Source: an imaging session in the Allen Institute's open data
# A change the cortex registers and the mouse ignores: inhibitory neurons in V1 during training

For an hour, a thirsty mouse ran on a disc and licked whenever a flashing picture was swapped for another. She was good at it, with one exception. When the new picture was one particular photograph of the eight, she nearly always ran straight on. Yet the inhibitory neurons of her primary visual cortex (V1) answered that change at least as strongly as any other.

Her remaining misses looked different. They came with a weaker response from these cells, and were more likely when two small groups of interneurons were in a particular balance before the picture appeared. This session therefore suggests two ways of failing at one task. It also shows how the inhibitory network divides up the time between one flash and the next, and between one reward and the next.

## The cells and the task

Cortical inhibition comes from several families of cells. From other work, parvalbumin (PV) cells follow local excitation and inhibit cell bodies. Somatostatin (SST) cells inhibit dendrites. VIP cells mainly inhibit SST cells, and so can release excitatory neurons. Layer 1 holds further types that receive long-range input.

In this four-month-old female, the calcium indicator jGCaMP8s was targeted to inhibitory neurons of all families. Two-photon imaging followed 416 of them, about 11 times a second, in eight planes from 40 to 300 µm deep, roughly layers 1 to 3. No family was separately marked, so every cell-type assignment below is a guess. Activity is given as percentage change in fluorescence (ΔF/F).

The session belongs to the training stage at which natural photographs replace gratings. A picture appeared for 250 ms, followed by 500 ms of grey, and repeated until it changed at an unpredictable moment. A prompt lick earned 10 µl of water, while licking too early postponed the change. The mouse reported 209 of 265 changes, with a median delay of 0.40 s, and licked at about 6% of repeats. She ran for 89% of the session, at a median of 35 cm/s. Pictures are named here by their numbers in the Allen Institute's collection.

## One picture drives the interneurons but not the mouse

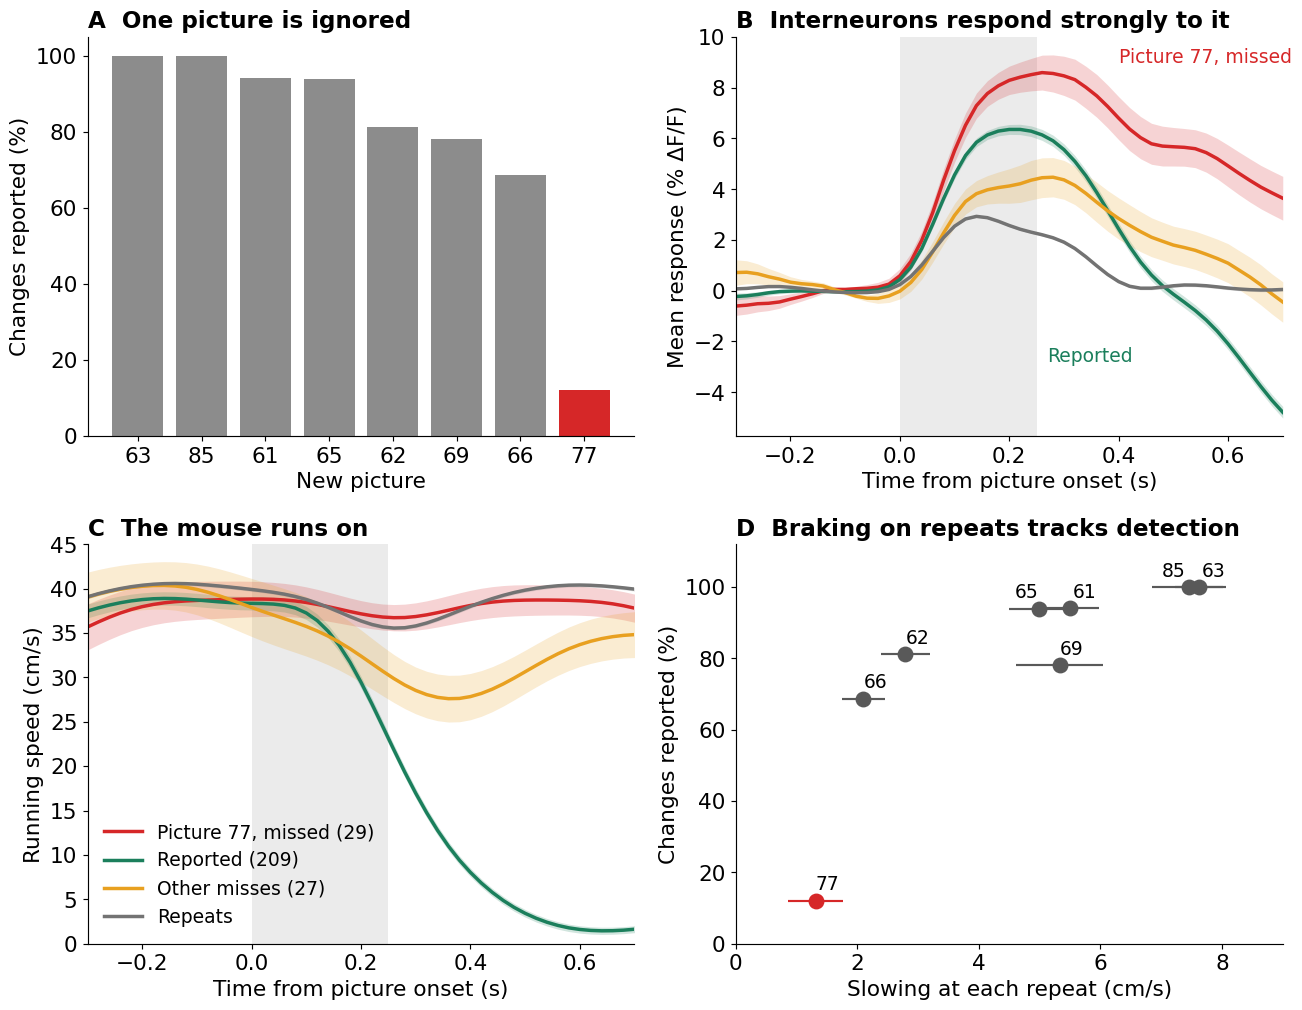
*Detection by picture (A), mean interneuron response (B), running (C), and braking on repeats (D). Grey marks the picture; bands and bars are standard errors.*

The mouse reported 88% of changes to seven of the pictures, but only 4 of 33 changes to picture 77 (12%). She failed on it both early and late in the hour. She had not lost interest, since she reported 29 of the 33 changes leading away from it.

The interneurons had no such blind spot. Between 50 and 250 ms after onset, essentially before any lick, the average cell rose by 2.8% for a repeated picture and by 6.0% for a reported change. For the missed changes to picture 77 it rose by 7.6%, narrowly the largest change response of the eight pictures and twice the response to repeats of that picture.

The pattern across cells was also that of an ordinary change. A readout of the population that had learned only from the other seven pictures recognised 20 of the 29 ignored changes (69%). It recognised 81% of reported changes on held-out trials, and mistook 5% of repeats. Picture 77 also remained the strongest when the glow of surrounding fibres, the neuropil, was subtracted in full.

So the failure was not a lack of signal in these cells. The extra response to a change probably reflects input that has not yet adapted: a model with depressing synapses reproduces adaptation, and part of the lopsided detection of picture pairs, in this task (Hu et al., 2021, PLoS Computational Biology). Here, however, a large unadapted response was not enough to produce a lick. One guess is that downstream circuits had not yet learned to act on this picture. Another is that its strong inhibition muted the excitatory output of V1, which was not recorded. The other pictures do not settle this. Pictures 63 and 66 both drove the interneurons about as hard (near 7%), yet the first was reported every time and the second was the next most often missed.

## The legs suggest two kinds of miss

The mouse braked slightly at each flash, by 4.8 cm/s on average, even when nothing changed and she did not lick. The size of this dip depended on the picture. It was about 7.5 cm/s for the two pictures she always reported and 1.3 cm/s for picture 77. Across the eight pictures, braking on repeats tracked detection closely (rank correlation 0.92). Each picture seems to have had its own hold on the motor system, which the size of the inhibitory response did not reliably predict.

On reported changes the dip became a full stop, beginning about 150 ms after onset. Hard braking, a loss of more than 15 cm/s, accompanied 96% of reported changes but only 1 of the 29 misses of picture 77. It accompanied 10 of the 27 other misses, compared with 16% of repeats.

Those other misses also depended on the picture, with 23 of the 27 falling on pictures 62, 66 and 69. But on them the interneurons responded weakly, with 4.0% against 6.0% on reported changes. The gap persisted after allowing for the old and new pictures, running speed and time in the session (p = 0.001). The population readout recognised only 11 of the 27. These look like lapses on the harder pictures, in which a weak sensory signal may start a movement that is never completed. With picture 77 the signal was strong and the movement did not start.

## Some cells rise before the flash, most often near the surface

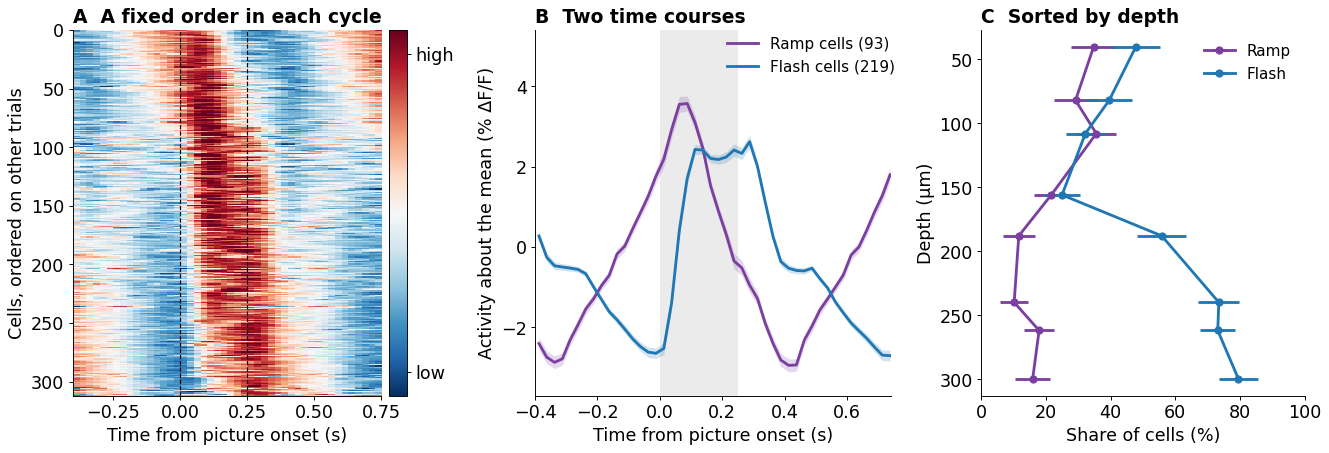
*Activity around a repeated picture: single cells (A), the two groups (B) and their share at each depth (C).*

Ninety-three cells (22%) climbed through the grey gap, peaked about 90 ms after the picture appeared, and fell while it was still on the screen. Call them ramp cells. Another 219 (53%), the flash cells, rose only once the picture appeared. Some peaked near 110 ms and others around the time it vanished, so that the group stayed high until about 290 ms. Ramp and flash cells are ends of a continuum.

They were distributed differently in depth. Ramp cells made up 33% of interneurons at 40–108 µm and 15% at 240–300 µm. Flash cells made up 39% of the upper group and 75% of the deep one. The ramp belonged to the cell bodies, for the surrounding neuropil did not show it and all 93 cells kept it when neuropil was fully subtracted. The count of flash cells is softer, dropping to 142 under that treatment, though they still favoured the deeper planes.

The 121 clearest flash cells reached half their peak at a median of 66 ms, most of them between about 40 and 120 ms. Their order was nearly the same in independent sets of trials (correlation 0.93). It did not follow depth, as upper and deep cells rose within a few milliseconds of each other.

VIP cells are known to ramp between familiar pictures and to be suppressed by their onset, whereas novel pictures excite them (Garrett et al., 2020, eLife). The ramp cells are therefore plausibly VIP cells, perhaps with some layer 1 types, and the flash cells mostly PV and SST cells. If so, the pattern typical of familiar pictures is already present at this stage of training. From the first to the last third of the hour, the flash cells' response shrank from 5.3% to 4.2%. The ramp held up, though whether it grew depends on how neuropil and slow dimming are allowed for.

A ramp need not be a prediction. It could be recovery from inhibition delivered by the previous flash. It also depended on movement: it averaged 3.7% during running, 1.9% when the mouse was slowing, and 0.8% in her rare still moments, which were mostly spent licking. It did not simply mirror her speeding up after each dip, being just as large when she ran steadily. No flashes were omitted, so expectation could not be tested directly.

## Stopping to drink turns the interneurons down

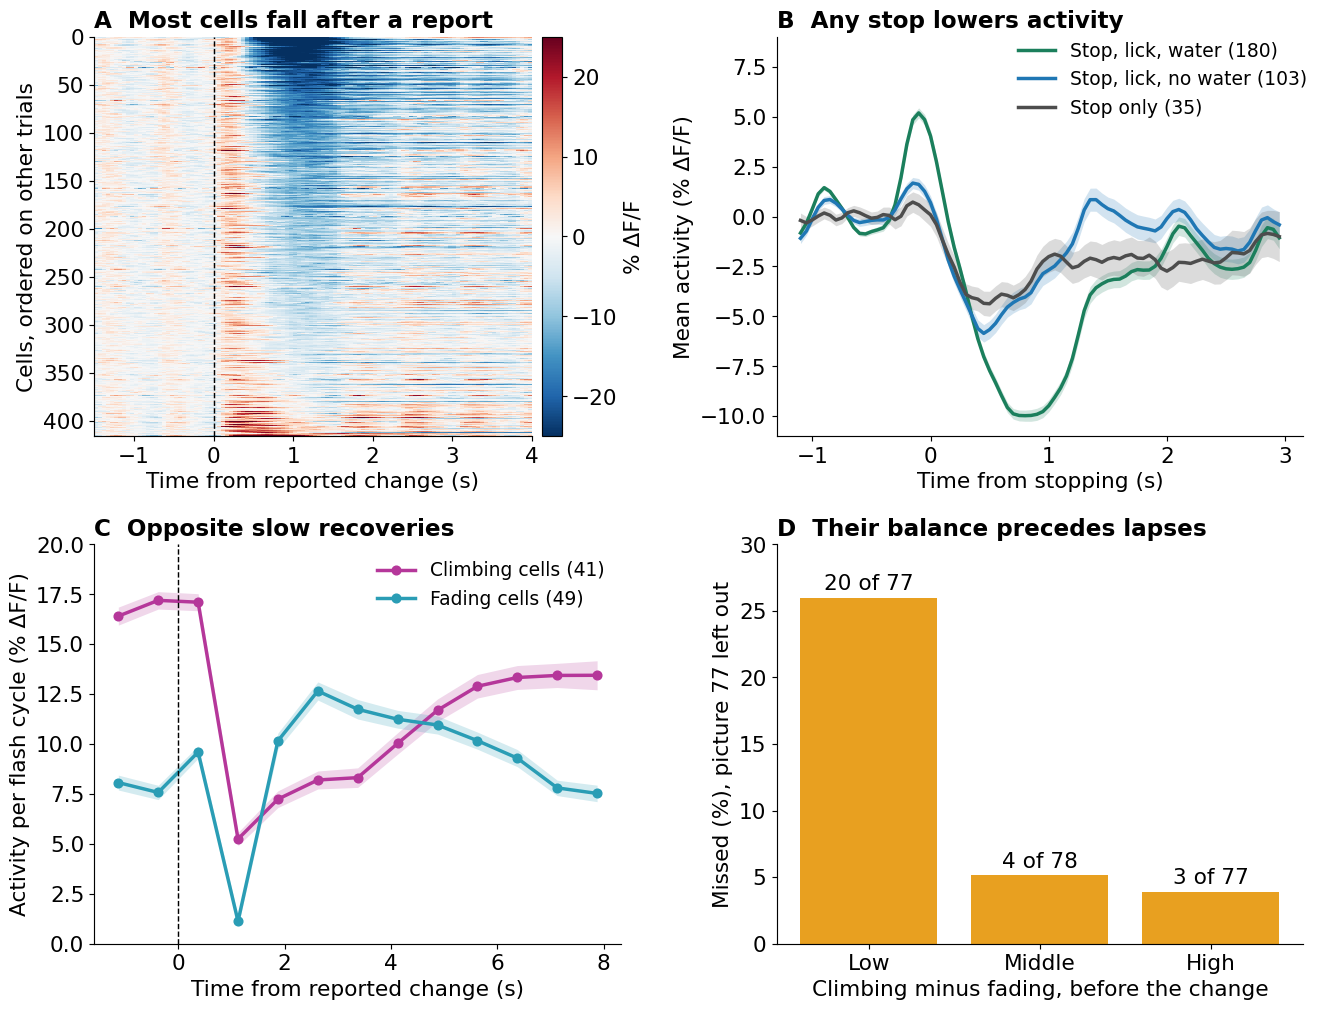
*The fall after a reported change (A), three kinds of stop (B), the two slow recoveries (C), and misses by the state just before the change (D).*

The change response was followed by a larger event of the opposite sign. About a second after a reported change, 343 cells (82%) fell below their earlier level and only 16 (4%) rose. The population lost 8.8 percentage points, with its trough at 1.2 s, and it dropped on 208 of 209 trials. Ramp cells fell almost twice as far as flash cells (13.9 against 7.4 points). Misses produced no fall.

Much of this goes with stopping. Activity fell by an average of 2 to 3 points when the mouse stopped without licking, by 4.0 when she stopped and licked in vain, and by 9.1 when she was rewarded. Rewarded stops were longer, but allowing for speed still left about 3 points unexplained. That remainder could belong to the water or to the licking, which cannot be separated here: a rewarded stop typically held eight licks and a fruitless one two.

Braking also seems to have shifted the brain. A few cells at the edge of the field, excluded here, brightened at each stop as if sliding into view, and mimicked reward responses. That shift peaked at 0.6 s and had largely gone by the trough, so it is unlikely to explain the fall.

Running is known to raise the activity of VIP, SST and PV cells during visual stimulation (Pakan et al., 2016, eLife), and withdrawal of that drive probably explains much of the fall. More surprising is the scarcity of cells excited after reward. During early learning of an auditory task, reward activates most VIP cells across the cortex (Szadai et al., 2022, eLife). In a mouse that halts a fast run to drink, any such signal was either absent or buried under the effect of halting.

## Two slow recoveries, and a warning of lapses

Running was back to normal 3 to 4 s after a reported change, but some interneurons kept changing. Between about 2.5 and 7 s, 41 cells climbed from 8% to 13%, still short of their 17% before the change. Another 49, having rebounded quickly, faded from 13% to 8%. These trends held with speed and picture accounted for, and each cell's trend repeated in independent trials (correlation 0.81). Half of the climbing cells were ramp cells, and 38 of the 49 fading cells were flash cells.

Different events seem to reset the two groups. Fading cells also faded after missed changes, by about half as much, as expected if they adapt to a repeated picture. Climbing cells did not climb reliably after misses, so their reset seems tied to stopping and drinking.

Their balance shifted the odds of an ordinary lapse. In the 750 ms before a change, when the climbing cells were lowest relative to the fading cells, the mouse missed 20 of 77 changes (26%). In the middle and top thirds she missed 5% and 4%. This leaves out picture 77. The step is not always so sharp: with the groups drawn slightly differently, the lowest third holds 16 to 18 of the misses and the middle third 8 to 10. The relation survived allowance for both pictures, speed, number of repeats, and time since the last lick and reward (p from below 0.001 to 0.02, depending on the grouping). The average activity of all cells gave no such warning.

A tempting guess is that VIP-like cells gradually regain the upper hand over SST-like cells after each reward, restoring a state in which the next change gets through. Yet with the same allowances, the balance did not predict the size of the interneurons' own response to the change. It could equally be a marker of arousal, which was not measured. The result rests on 27 misses and emerged from several groupings of cells, so it needs repeating in another animal.

## Each picture sets its own pattern across the cells

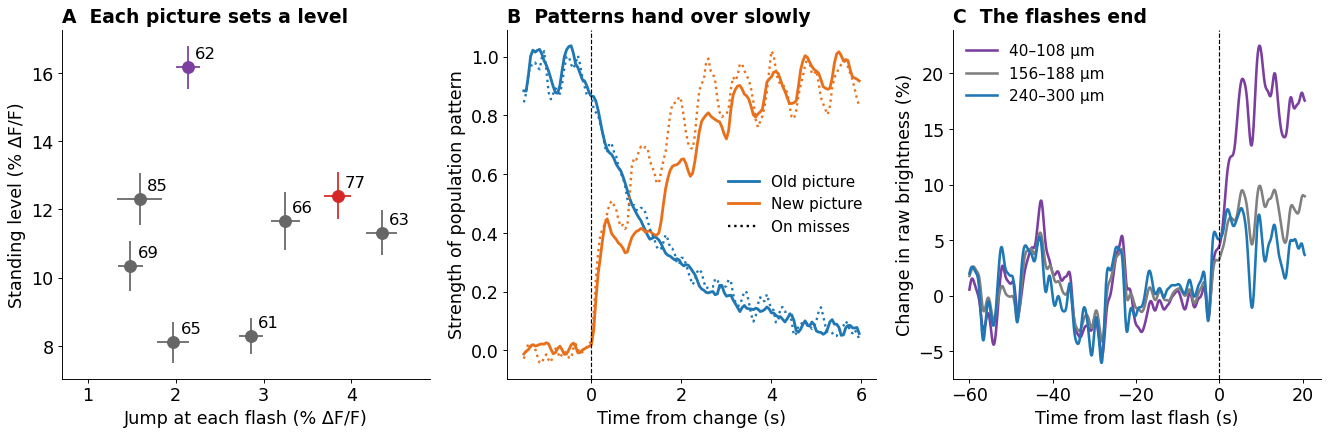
*Flash response against sustained level for each picture (A), the handover between pictures (B), and the end of the task (C).*

Judged by their jump at each flash, these cells were broadly tuned. Only 136 (33%) distinguished the pictures reliably, and the typical responsive cell gave at least half its best response to five of the eight. Sparseness was 0.2 on a scale from 0 (all pictures equal) to 1 (one picture only). Single responses were unreliable. A typical flash cell's jump to its best picture averaged 6.5% but varied by 18 points between flashes, measurement noise included.

The level on which those jumps rode, built up over several flashes, told much more. In 397 cells (95%), mean activity over the whole flash cycle depended on the picture; shuffled picture labels usually gave no such cell. The population identified the picture on 99% of held-out repeats, even in the last 200 ms of grey. Running speed alone managed 20%, against a chance level of 12.5%.

These preferences were stable. A cell's profile across pictures correlated at 0.90 between the two half-hours, close to the 0.93 between interleaved trials. Patterns from the first 20 minutes still identified 98% of pictures in the last 20.

Level and jump favoured different pictures. Picture 62 evoked a modest jump but held the population at 16%, against 11% for the rest, and was the favourite of 42% of the selective cells. It lifted ramp cells from 16% to 26%. VIP cells are known to prefer weak stimuli (Millman et al., 2020, eLife), so this picture may place little contrast on this patch of cortex. That is a guess, as the pictures were not available to inspect.

After a change, the old pattern took about a second to halve, and roughly 15% of it remained at 4 s. This resembles a memory of the previous picture, but slow calcium clearance is the likelier cause. The decay was smooth, was much the same on hits and misses, and passed undisturbed through the fall at reward. Moreover, estimated firing events already signalled the new picture on 78% of first flashes. The picture-specific pattern is well supported, but its persistence is not evidence of sustained spiking.

## When the flashes ended, the upper cells surged

Imaging continued for 20 s after the last flash, presumably with a blank screen. Within seconds, cells at 40–108 µm brightened by 17% in raw fluorescence, compared with 5% for the deepest cells and 5% for the neuropil. Thirty-five of 153 upper cells brightened by more than a fifth, but only 1 of 160 deep cells did. Among upper cells, ramp cells rose more than their neighbours (medians of 16% and 7%). Meanwhile the mouse slowed to half her usual speed, which ordinarily lowered activity.

The upper cells had not stayed this bright for so long in 48 minutes. They had dimmed by 15% over the session, but the neuropil had dimmed by 9%, so much of that may be bleaching or drift. One reading of the surge is that the stream of pictures holds these cells down, and that the ramp in each gap is the beginning of a release which the next flash cuts short. This fits the larger VIP ramps seen when a flash is omitted (Garrett et al., 2020).

But the task ended only once, and arousal would explain the surge too. Some 21 minutes earlier, with the pictures still flashing, the upper cells brightened by 19% for a few seconds as the mouse set off after a long stop. Largely the same cells led both surges (correlation 0.74). Nor were the upper cells any brighter in the 20 s without pictures before the task than in the first minutes of flashing.

## What this adds up to

In this one mouse, the interneurons of upper V1 varied on three time scales. Within each flash cycle, activity passed from ramping cells, commonest near the surface, to picture-driven cells, commonest deeper down. Within each trial, it dropped when she stopped to drink and then, in two small groups, recovered along opposite paths. Across the hour, each picture kept its own pattern.

The state of this network gave some warning of her occasional lapses. It did not account for her one near-total failure. That explanation may lie in the excitatory output of V1, or in the circuits that learn what to do with it.

